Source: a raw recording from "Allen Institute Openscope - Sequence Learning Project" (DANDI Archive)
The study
Head-fixed mice on a running wheel passively watch three 2 s greyscale natural movie clips (A, B, C) during two-photon imaging of four visual cortical areas, before, during and after training on the fixed sequence A-B-C. It asks whether neurons come to predict a learned sequence, and whether this is common to several areas.

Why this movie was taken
It is one of many recordings, not chosen for what it shows, and may be uneventful. Awake male mouse 695164 (139 days; Cux2-CreERT2;Camk2a-tTA;Ai93), posteromedial visual cortex (PM), 163 µm deep, 65 min into its first recorded training session, in the random-order period after 500 A-B-C repeats. GCaMP6f in upper-layer excitatory neurons brightens when a cell fires. Left: fluorescence. Right: dF/F against each pixel's clip median, 0% (black) to +27% (white); flickering speckle is noise. 142 frames, 0-59.32 s, about 0.42 s apart, each averaging 4 raw frames; smoothed; 1.17 µm pixels; motion-corrected by the authors. Onsets (s): A 6.8, 12.8, 36.8, 50.8, 54.8, 58.8; B -1.2, 28.8, 30.8, 38.8, 40.8; C 2.8, 10.8, 16.8, 18.8, 20.8, 24.8, 26.8, 48.8; grey 0.8, 4.8, 8.8, 14.8, 22.8, 32.8, 34.8, 42.8, 44.8, 46.8, 52.8, 56.8. Running (3 s means): near 0; 3 cm/s at 21-24 s.

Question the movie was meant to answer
Which cells, if any, change brightness, when, and is there any relation to clips, grey screen or running?

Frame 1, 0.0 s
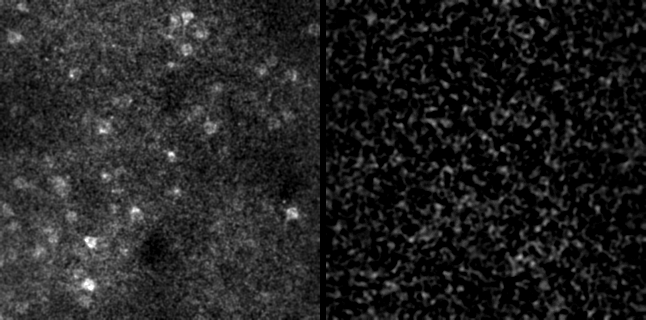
These are layer 2/3 excitatory neurons of area PM, a higher visual area that receives input from primary visual cortex and other regions. When such a cell fires, calcium enters through voltage-gated channels, binds GCaMP6f and brightens the soma within a fraction of a second; the signal then fades over roughly a second, so each 0.42 s frame blends together closely spaced spikes. A few dozen somata stand out from the dim haze of out-of-focus neurites and cells. Several are rings with dark centres, as expected when the sensor stays in the cytoplasm and out of the nucleus. A few compact, brighter somata may hold more sensor or more resting calcium, so brightness alone does not show firing. The dark patches are probably blood vessels or their shadows.

After 500 A-B-C repeats, the clips now come in random order, so a cell's response to a clip's content can be separated from its response to the expected order. The mouse is nearly still, 1.2 s into clip B. The population looks quiet: the dF/F map holds only scattered speckle, with no clear soma-shaped rise in the close-up or elsewhere. Any response to B here is too weak or sparse to detect, which is plausible for upper-layer cells that fire rarely and selectively.

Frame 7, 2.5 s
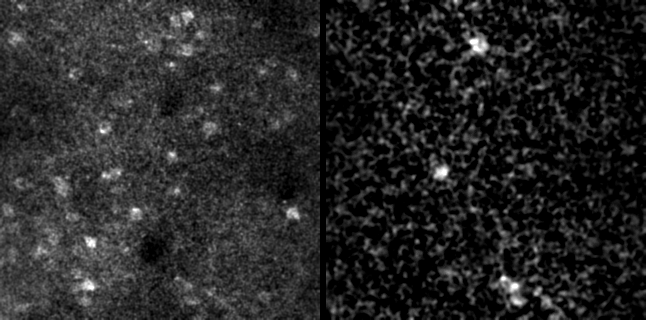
A few cells in this PM population fire during the grey screen that followed clip B, while most stay quiet. The clearest is a dim soma beside the cluster of bright somata: its calcium begins to rise about 0.5 s after grey onset, peaks, sags, then climbs higher by 2.5 s. That uneven course suggests two bouts of spiking, with the second adding calcium before the first had cleared. At 2.5 s a second soma, next to a steadily visible neighbour, lights up abruptly, as does a patchy group below the large vessel shadow that probably includes one or more somata and perhaps a neurite. These are soma-sized and well above the speckle, but so far last only one frame.

The dF/F background also lifts slightly, perhaps from shared neuropil input or a small focus shift. Clip C starts at 2.8 s, so it is unlikely to drive these rises. They could be delayed responses to B's offset or spontaneous firing; the mouse is nearly still, giving no sign of a running effect.

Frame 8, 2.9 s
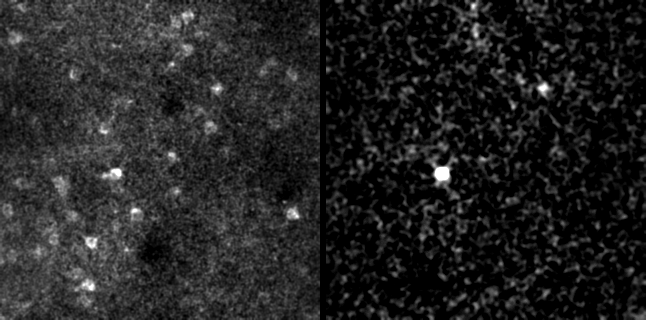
One neuron now dominates the PM population: the soma beside the steadily visible neighbour, which lit up at 2.5 s, brightens further until it saturates the dF/F scale and stands out in raw fluorescence. A second, larger rise in the same cell body supports real spiking, probably a burst that adds calcium faster than GCaMP6f releases it. Its neighbour does not follow, so the drive looks specific to one cell. The rise began before clip C's 2.8 s onset, so C did not start it, though early C input could add to it.

The dim soma near the bright cluster loses most of its signal in one frame, leaving only faint patches nearby, and the group below the vessel shadow vanishes. The tissue holds still across this step, so movement does not explain the loss, which fits brief firing followed by clearance; one frame is still too little to confirm that the group fired. Another soma, in the upper half of the field away from the burst, brightens modestly, so far in one frame only.

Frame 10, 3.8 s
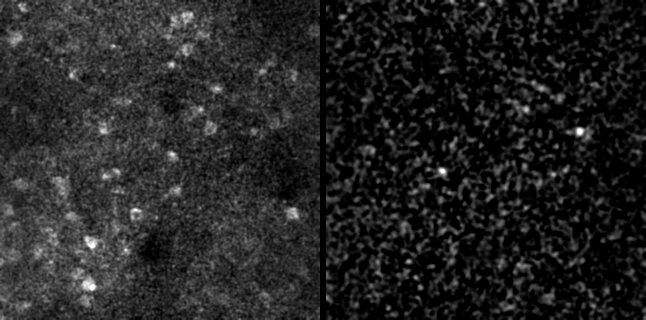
The bursting neuron has largely stopped firing, and its calcium is being cleared. Its soma still saturates the dF/F scale at 3.4 s but shrinks to a small remnant by 3.8 s, and in raw fluorescence it is now about as dim as its neighbour. A steep rise followed by a fall over roughly a second is what GCaMP6f shows when a short burst ends and pumps and buffers remove the calcium. The cell fades during the first second of clip C, so C does not sustain its firing, which fits a burst begun in the grey period.

The soma in the upper half of the field lost its rise within one frame, so its firing remains doubtful. A different small soma, on the far side of the field from the burst, brightens at 3.8 s, with a fainter rise in a cell between them. About 1 s into C, these could be clip-driven, but one frame and one presentation cannot separate that from spontaneous firing.

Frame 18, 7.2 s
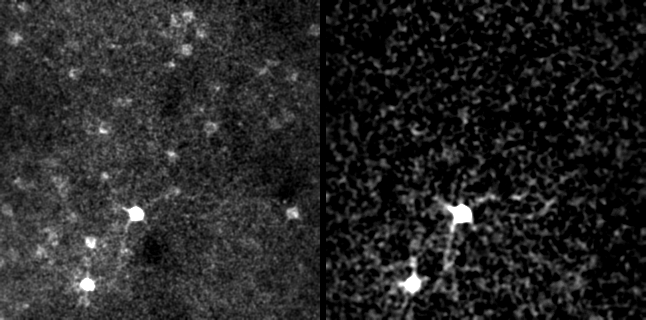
Two PM neurons fire hard almost together just after clip A begins. The ring-shaped soma beside the large vessel shadow and the lowest bright soma of the nearby cluster sit at baseline at 6.7 s, then saturate dF/F at 7.2 s, about 0.4 s after A's onset. Calcium also rises in their processes: several dendrites of the first cell, running tens of micrometres, and short stretches by the second, probably as spikes back-propagate and open calcium channels there. The first soma's dark nucleus is hidden by display saturation.

The bright soma between them shows no comparable rise, so high resting brightness does not predict firing. The latency suits a visual response to A's onset or early content, perhaps through shared input, but one trial cannot exclude coincidence; the mouse is nearly still.

Before this, most of the population stayed quiet through late C and the grey screen. The small soma that rose at 3.8 s fell to about half but stayed weakly raised until about 5.0 s, into grey, so its rise was real firing yet not tied to C's end. The dim soma that fired after B ended showed only a faint rise just after grey returned.

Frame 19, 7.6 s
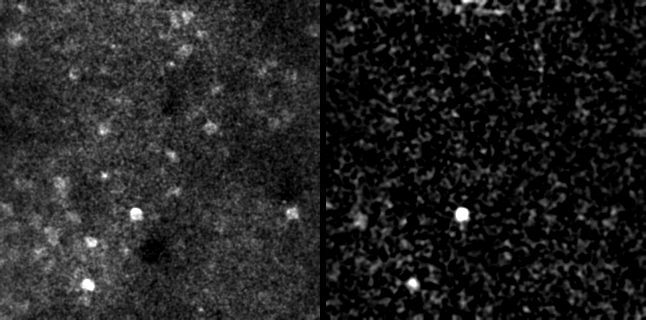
Both neurons have probably stopped firing or slowed sharply, and their calcium is now being cleared, although clip A is only 0.8 s old. The soma beside the vessel shadow still saturates dF/F but has contracted to a compact disc, and the lower soma has shrunk to a small bright core; each keeps about 60% of its rise. This suggests brief bursts near A's onset rather than firing sustained through the clip.

The dendrites empty first: the long processes of the first cell are gone except for a short stub, and the second cell's have vanished. Their rise falls from about 17% to under 2% in one frame. If dendrites merely cleared at the somatic rate, about 10% would remain, well above the noise, so they really do lose calcium faster. Thin processes have more membrane per volume, so pumps probably lower their calcium sooner than in a soma. The tissue neither shifts nor blurs at this step, so movement is an unlikely cause.

Elsewhere the population stays quiet; a faint patch to one side of the pair is too weak and brief to count as firing.

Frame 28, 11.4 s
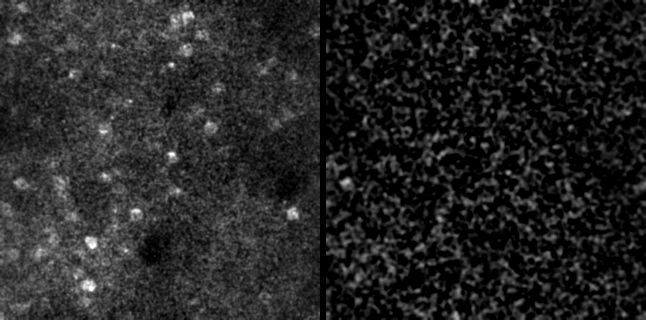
Both A-onset neurons have cleared their calcium and stay silent for the rest of the clip. Their somata fade through 8.0 s and are at baseline by 8.4 s, and the first is a ring again by 8.8 s. The field dims by only about 1% at 8.4 s, far too little to produce this drop. This supports brief onset bursts, and neither cell fires detectably when A ends.

A different small, dim soma fires after the return to grey. It flares beside the middle bright cell of the cluster at 9.3 s, about 0.5 s after grey onset, and leaves a faint remnant at 10.1 s, a decay that fits a few spikes. It is not the cell that rose after B's offset, which lies about 250 µm away beside the upper group of bright somata. That cell shows no clear rise this time, so its link to clip offset is not yet secure.

As clip C begins, a small soma at the field's edge brightens modestly, from its first frame to 0.6 s in. One presentation cannot show that C drives it. The mouse is still near rest, so running explains none of this.

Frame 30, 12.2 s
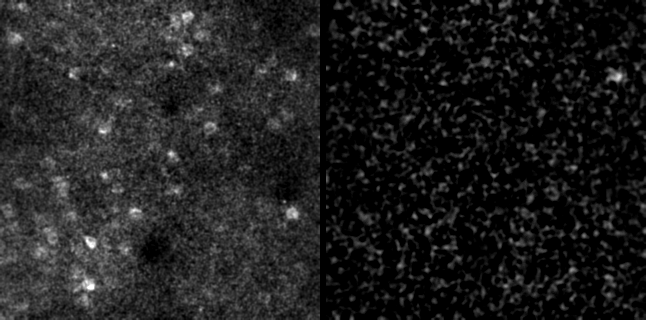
One PM neuron, silent until now in this C presentation, fires a short burst about 1 s into the clip. The faint soma near the field's edge, on the opposite side from the one that brightened at 11.4 s, goes from baseline to dF/F saturation in one frame at 11.8 s and shows as a bright ring in raw fluorescence. By 12.2 s only a weak, ragged patch remains, so spiking has probably stopped and calcium is being cleared while C still plays. The field dims by only about 1% meanwhile, too little to account for the fall. Faint streaks leading from the soma at 11.8 s are probably dendrites filling with calcium, but they barely exceed the speckle.

Its neighbours stay quiet, so the drive looks selective. The timing suits a response to content within C rather than to its onset, though one trial cannot exclude spontaneous firing. The soma that rose as C began is back at baseline by 11.8 s; so brief a rise fits a few spikes near C's onset and leaves it a candidate for a C response.

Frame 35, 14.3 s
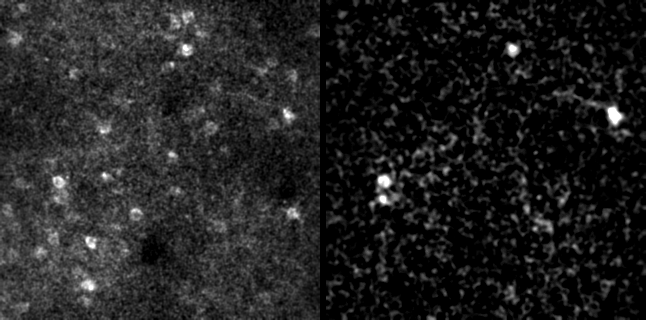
Clip A starts at 12.8 s, and PM neurons fire in succession as it plays. By 13.0 s the lowest bright soma of the cluster saturates dF/F, repeating its burst at the previous A onset; a small remnant persists at 13.5 s as calcium clears. That repeat strengthens the case for an A-onset response. Its former partner beside the vessel shadow stays silent, so that cell's response is at best unreliable, while the bright soma between them now rises too.

Later spiking shifts to other cells. A soma far from the cluster saturates at 13.5 s, fades, then rises again at 14.3 s; the tissue holds still, so this is probably two bursts. Of two stacked somata, one fires at 13.9 s and both by 14.3 s, when a cell near the field's edge also fires and calcium fills a dendrite tens of micrometres long. Different cells may follow different moments of A, but these later cells showed no comparable burst during the first A. The mouse is nearly still.

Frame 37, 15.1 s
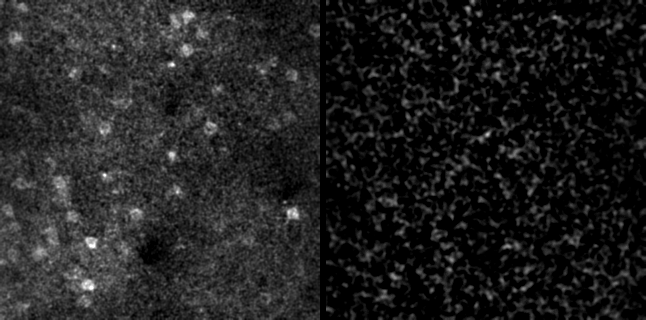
The PM neurons that fired late in clip A fall silent together. By 14.7 s, just before A ends at 14.8 s, the edge cell and the upper of the two stacked somata keep only faint remnants. The lower stacked soma is barely above the speckle, and the soma far from the cluster is back near baseline. By 15.1 s all four are at baseline. The drop starts before grey appears, so A's offset did not cause it; spiking probably stopped while A still played, leaving pumps and buffers to clear the calcium. GCaMP6f can fade this fast after a few spikes. The field dims by only about 1% without blurring or shifting, so a focus change is an unlikely cause of falls this large; shared input ending for all four at once would fit better, though this is a guess.

The edge cell's dendrite is lost too, as after the earlier burst. No cell shows a convincing rise 0.3 s into grey; one tiny bright spot is too small to be a soma. The dim soma beside the upper group, which rose after clip B ended, is still quiet, but its rise then took 0.5-0.9 s, so this is not yet a test.

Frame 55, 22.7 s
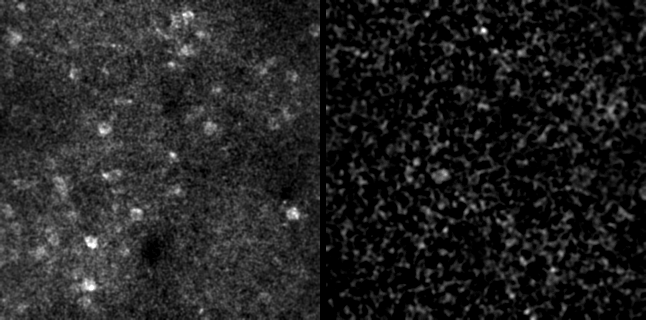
The dim PM soma beside the upper group fires again after a clip gives way to grey. It rises about 13% at 15.6 s, 0.8 s after A ends, close to its delay after B, and a thin process about 50 µm away rises with it, perhaps its dendrite. This favours an off response.

Across the three C clips that follow (16.8, 18.8 and 20.8 s), most neurons stay quiet, but one repeats. The small edge soma that rose as C began at 10.8 s rises about 16% at 17.2 s, 0.4 s into the first C, and again, 1.4 s into the second, at 20.2 s; it is silent in the third. A C response that weakens with repetition would fit, but so few trials cannot exclude chance. A compact spot, perhaps a dendrite or a cell caught at its edge, peaks near 19.8 s.

The mouse walks slowly from about 21 s without a broad population increase. The neuron that burst at 2.5-3.4 s rises again at 21.9 s, peaks near 23% at 22.3 s and is fading by 22.7 s. That overlaps the walk, but its first burst came at rest.

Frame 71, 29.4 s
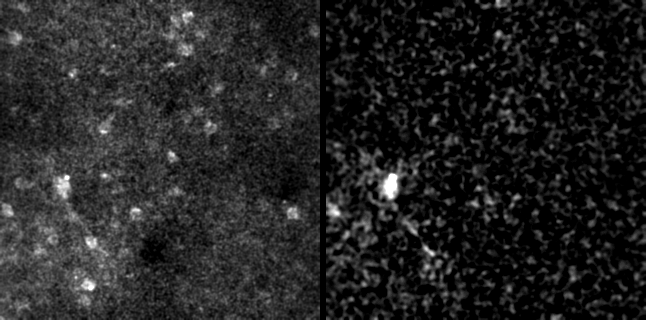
The PM soma that rose at earlier C onsets gives its strongest burst here: it climbs about 55% at 25.2 s, 0.4 s after C follows grey, and is almost clear by 25.7 s. It stays silent when C repeats at 26.8 s, so a C response may adapt.

In the grey screen before, several cells fire while the mouse walks. The upper soma that fired in A rises at 23.6-24.4 s, a small soma at the field's edge fires at 23.6 s, and the early bursting neuron rises weakly. The suspected off soma rises to about 14% at 24.0-24.4 s, 1.2-1.6 s into grey. Walking, C's offset or chance could each contribute, but some of these cells also fire at rest.

As clip B begins, a dim soma touching the stacked pair goes from baseline to dF/F saturation at 29.4 s, 0.6 s after onset. Calcium also fills a process passing the cluster's middle bright soma, probably a dendrite invaded by back-propagating spikes. A soma at the nearby field edge rises more weakly, and haze around both suggests local neuropil activity. B's content, its unexpected place after C or chance could explain this.

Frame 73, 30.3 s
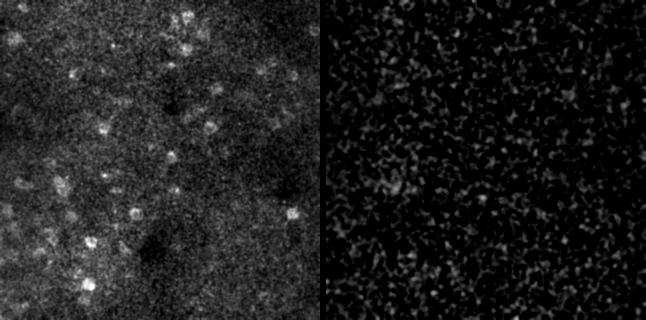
The PM neuron that fired at B's onset has probably stopped spiking or slowed sharply, and its calcium is being cleared while B still plays. Its soma keeps about 70% of its rise at 29.9 s, then only a faint patch 1.5 s into B, when raw fluorescence shows a dim, elongated body. This stepwise fall over about a second fits a short burst near B's onset better than firing sustained through the clip.

The process beside the cluster has already lost about four fifths of its rise by 29.9 s, while the soma is still bright. That repeats the order seen after the first A burst and supports its being a thin dendrite that clears calcium faster than the cell body. The rise at the field edge and the surrounding haze vanish in the same step, so they were brief; the tissue stays sharp and still, so a focus change is an unlikely cause.

No other soma takes over convincingly. B repeats at 30.8 s, which will test whether this cell responds to B's content.

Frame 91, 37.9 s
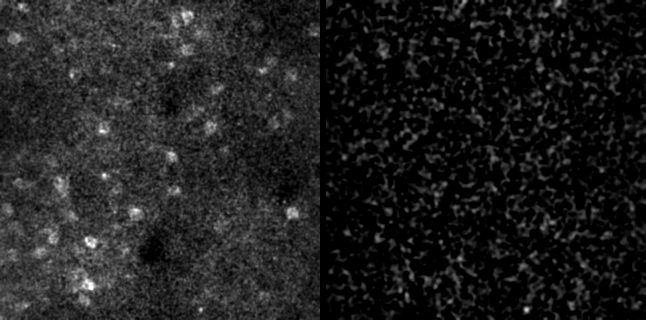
Several PM neurons fire in the grey screen after the second B. The suspected off soma beside the upper group rises again, about 11-13% from 33.7 s, 0.9 s after B ends, strengthening its link to the end of a clip. A dim soma touching the middle bright cell of the cluster saturates dF/F at 34.1 s and is clear by 35.3 s. It lies about 20 µm from the soma that fired at 9.3 s, so it is a neighbour, not a repeat. The strongest burst is in the neuron that fired at 2.5-3.4 s: it rises at 34.5 s, 1.7 s into grey as before, and saturates at 34.9 s. Its silence after other clips makes a grey response unreliable.

The neuron that fired at B's onset stays quiet through the repeat, so B's content alone does not drive it reliably.

A dim soma in the upper half rises modestly at 35.8-36.6 s, before A. Another small soma by the middle bright cell fires at 37.0 s, just after A begins, and is clear by 37.9 s. The cluster's A-onset neuron stays silent throughout, so it misses this A. The mouse is nearly still.

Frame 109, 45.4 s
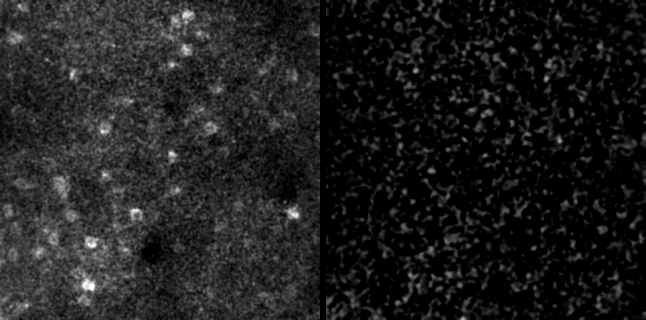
Single PM neurons keep firing briefly in turn. The strongest, a soma in the upper half, saturates dF/F at 38.3 s, 1.5 s into A, with faint streaks that are probably its dendrites; it still glows at 38.7 s, then clears as B begins. Its timing suits content late in A, but it was silent late in the earlier As.

During the second of two back-to-back B clips, a dim soma beside a steadily visible ring-shaped cell nears saturation at 41.7 s, 0.9 s into the clip, and is clear by 42.9 s. It is the soma that rose in grey before A at 36 s, so B is not its only trigger. The neuron that fired at 29.4 s stays silent through both Bs, again arguing against reliable drive by B. The first B followed A, as in training, yet no cell answers it clearly.

After B ends, the suspected off soma rises by about 9% at 43.8-44.2 s, 1.0-1.4 s into grey, and the thin process that rose with it at 15.6 s brightens at 43.8 s. This is weaker than before but at a similar delay. The mouse is nearly still.

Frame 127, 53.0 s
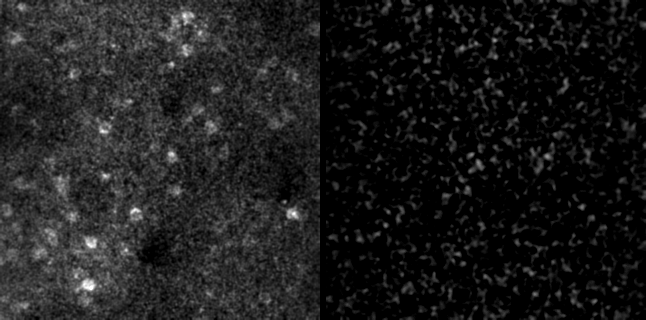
The small edge soma that fires early in C does so again: after more than 5 s of grey, clip C begins at 48.8 s and it rises about 14% at 49.2 s, then is nearly clear by 49.6 s. It has now risen in five of eight C clips, at 0.4-0.6 s in four of them, and in no A, B or grey. Its weak or absent responses when C follows C fit adaptation. It is the best candidate here for a clip-selective response.

Other cells fire singly. In late grey, another soma at the same edge, which also rose with B at 29.4 s, rises modestly at 48.0 s, as does the dim soma that fired at 41.7 s. A bright soma on the opposite edge then fires at 48.4 s, before C, and is still fading as C starts, so C did not cause it.

During A, a dim soma rises at 51.7-52.2 s, and a small, steadily visible soma brightens weakly at 52.2 s, 1.4 s into the clip. The cluster's A-onset neuron stays silent. The mouse is nearly still, so running explains none of this.

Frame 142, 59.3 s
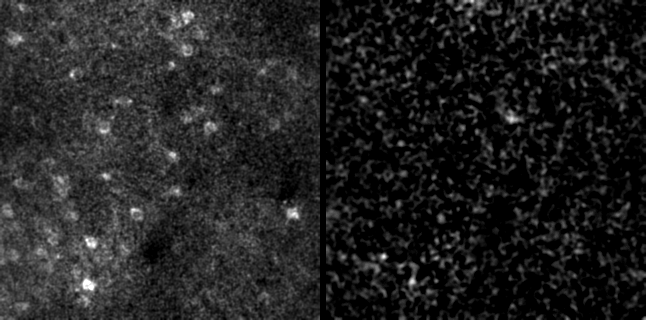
Two neighbouring PM neurons fire in turn while clip A plays. A dim soma saturates dF/F at 55.1 s, 0.3 s after A's onset. By 56.4 s it is at baseline, and a small, steadily visible soma about 20 µm away nears saturation instead, 1.6 s into A. That second cell also brightened 1.4 s into the previous A, hinting that it follows a late moment of the clip. Both have cleared by 57.2 s, fitting short bursts.

The suspected off soma rises about 15% at 57.6 s, 0.8 s after A gives way to grey. It has now risen to some degree after all nine switches from clip to grey, clearly after five of them, and stays near baseline during clips.

The cluster's A-onset neuron is silent at 55.1 s but rises about 13% in the first frame of the last A, with a remnant at 59.3 s; no focus change accompanies this. It has answered three of six A onsets, so its response is selective but unreliable. A dim soma in the upper half that fired at 41.7 s rises modestly too.

Overall, firing is sparse and brief, with two cells tied to grey and to C, and no clear link to running.

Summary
Spikes open calcium channels in these layer 2/3 PM neurons, and GCaMP6f reports the calcium until pumps and buffers remove it. The neurons fire sparsely: single cells or small groups burst briefly, usually clearing within about a second, while most stay quiet. Two cells follow the stimulus. A dim soma beside the upper group rises when a clip gives way to grey (for example 1.7, 15.6, 24.4, 34.1 and 57.6 s). A small edge soma rises early in C (11.4, 17.2, 25.2, 49.2 s; later in C at 20.2 s). Two cells fire together 0.4 s into A at 7.2 s, with calcium in their dendrites; one repeats at 13.0 s and weakly at 58.9 s. Other bursts look scattered: one neuron at 2.9, 22.3 and 34.9 s, four cells at 13.5-14.3 s, and single cells at 29.4, 34.1, 38.3, 41.7, 48.4 and 55.1 s. The tissue stays still and in focus, so these changes are not movement.

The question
The movie answers much of it. The grey cell rises to some degree after all nine switches from clip to grey, clearly (11-23%) after five, about 0.5-1.7 s in. It stays near baseline during clips and does not restart when grey continues. The C cell rises in five of eight Cs and in no other stimulus. Both links survive shuffling the stimulus labels across all cells measured (p about 0.001-0.004), though one minute is a small sample. The best A candidate, the cluster's lowest bright soma, answers three of six A onsets and nothing else; this is weaker evidence. The B-onset cell (29.4 s) ignored later Bs. A few cells fired during the one slow walk (21-24 s), some of which also fired at rest, so running has no clear effect. Prediction of the sequence cannot be judged.

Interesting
First, one neuron signals the end of clips. Grey-responsive cells are known in mouse V1 layer 2/3 (PMC10849505). It may prefer contrast offset or grey itself; its fading as grey continues favours offset. I am fairly sure of the link, not the cause. Varying grey luminance and clip duration would test it.

Second, the C cell answers four of five Cs that follow grey, but only one of three that follow C, and then late. Adaptation would explain this; confidence is low to moderate. Repeating C at varied intervals would test it.

Third, dendrites lose their signal before the soma: at 7.2-7.6 s they fall from 17% to under 2% while the somata keep about 60%, and the order repeats after 29.4 s. I am fairly sure of the order. Their high surface-to-volume ratio probably speeds removal, but dendrites may also hold calcium for less time for other reasons. Faster imaging of soma and dendrite while blocking calcium pumps would test this.

